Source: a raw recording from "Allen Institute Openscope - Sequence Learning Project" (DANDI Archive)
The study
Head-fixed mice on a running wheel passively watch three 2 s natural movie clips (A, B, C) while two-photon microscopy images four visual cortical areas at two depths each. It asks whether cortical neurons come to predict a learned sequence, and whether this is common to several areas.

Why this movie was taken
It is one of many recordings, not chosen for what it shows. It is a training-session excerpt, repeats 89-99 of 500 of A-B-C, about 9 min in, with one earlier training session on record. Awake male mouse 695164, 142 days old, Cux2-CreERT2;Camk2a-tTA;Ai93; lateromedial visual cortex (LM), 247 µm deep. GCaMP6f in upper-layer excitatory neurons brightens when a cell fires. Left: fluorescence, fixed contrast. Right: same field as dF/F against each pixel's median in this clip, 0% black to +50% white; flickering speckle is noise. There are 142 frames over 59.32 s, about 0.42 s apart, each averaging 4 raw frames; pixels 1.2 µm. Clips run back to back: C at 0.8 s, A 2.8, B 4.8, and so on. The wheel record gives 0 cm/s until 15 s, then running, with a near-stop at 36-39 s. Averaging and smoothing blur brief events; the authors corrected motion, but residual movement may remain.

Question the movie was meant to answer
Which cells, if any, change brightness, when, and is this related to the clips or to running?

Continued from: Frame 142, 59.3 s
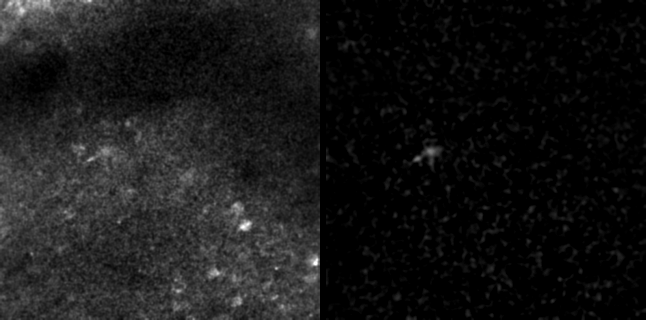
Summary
In mouse visual cortex generally, layer 2/3 excitatory neurons fire sparsely when visual and local inputs drive them past threshold. Calcium then enters and GCaMP6f brightens, fading as calcium is cleared. Here in LM, a few cells at a time did this while most stayed quiet. Bursts occurred before running (2.9, 4.6–5.0, 8.8 and 12.2 s). Activity was busiest from 16.4 to 36.6 s, early in the run, with several bursts lighting dendrites, and sparser afterwards although running was as fast or faster.

Matching positions shows that much of the activity comes from the same cells returning at the same clip phase. Small resting structures kept their contrast through most of the run, so focus shifts probably explain little of it, though they may alter weak signals, especially around 25.7 s.

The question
Largely answered for single cells. An upper-corner cell fires at seven of ten C-to-A changes (2.9, 14.7, 21.0, 26.9, 32.8, 45.0, 50.9 s). A lower-corner cell fires early in C, strongly at 25.7, 31.6, 49.6 and 55.5 s and weakly in the first four Cs. A ring-shaped cell fires late in C (20.2, 26.5, 32.4, 50.5 s). These timings recur more than shuffled timing predicts (p < 0.001), though the cells were picked for being active. A lower-edge cell fires 1.3–1.4 s into B (12.2, 18.1, 36.2 s), and another late in three consecutive As (16.4, 22.7, 28.6 s). None responds every cycle, as known for natural movies in V1 [PMC8397750].

Running brings no lasting population-wide rise. Diffuse signal climbed 8–10% at 16.8 and 20.6 s, but rises that large also occur in recordings of the same mouse standing still. The lower-corner cell gave about 10–20% while still and over 40% in four Cs during running, which fits the larger responses of V1 excitatory cells during locomotion [PMC5030095]; yet it was weak or silent in three other Cs after running began, so gain alone is not the answer. Quiet cells may still spike: in this mouse line only about a quarter of two-spike events were detected in images degraded to mimic a large field of view [PMC8060029].

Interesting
First, the upper-corner cell seems to mark the end of C rather than the start of A. In a recording of the same field six days earlier, with clips in random order and before any sequence training, a cell at the matching position fired as C ended in four of five Cs, whether A, B or grey followed, and stayed silent at the four A onsets in view that did not follow C. I am fairly confident it is the same cell. A late-C feature or C offset then explains it without learned prediction of A; pairing C with different successors after training would test this.

Second, dendrites darken before somata (16.4–16.8, 36.6–37.9, 49.6–50.1 s). This probably reflects back-propagating spikes with faster calcium kinetics in thin processes [PMC12929537]. I am moderately sure. Fast volumetric imaging of sparsely labelled cells could test it.

Third, a lower-edge neuron stays high through A from 21.0 to 22.7 s and recovers by 24.8 s. Its bright area shrinks, regrows and finally swells with dendrites lit, so it probably fired repeatedly. I am fairly sure; unclipped traces with spike inference, or a targeted electrical recording, would tell how often.

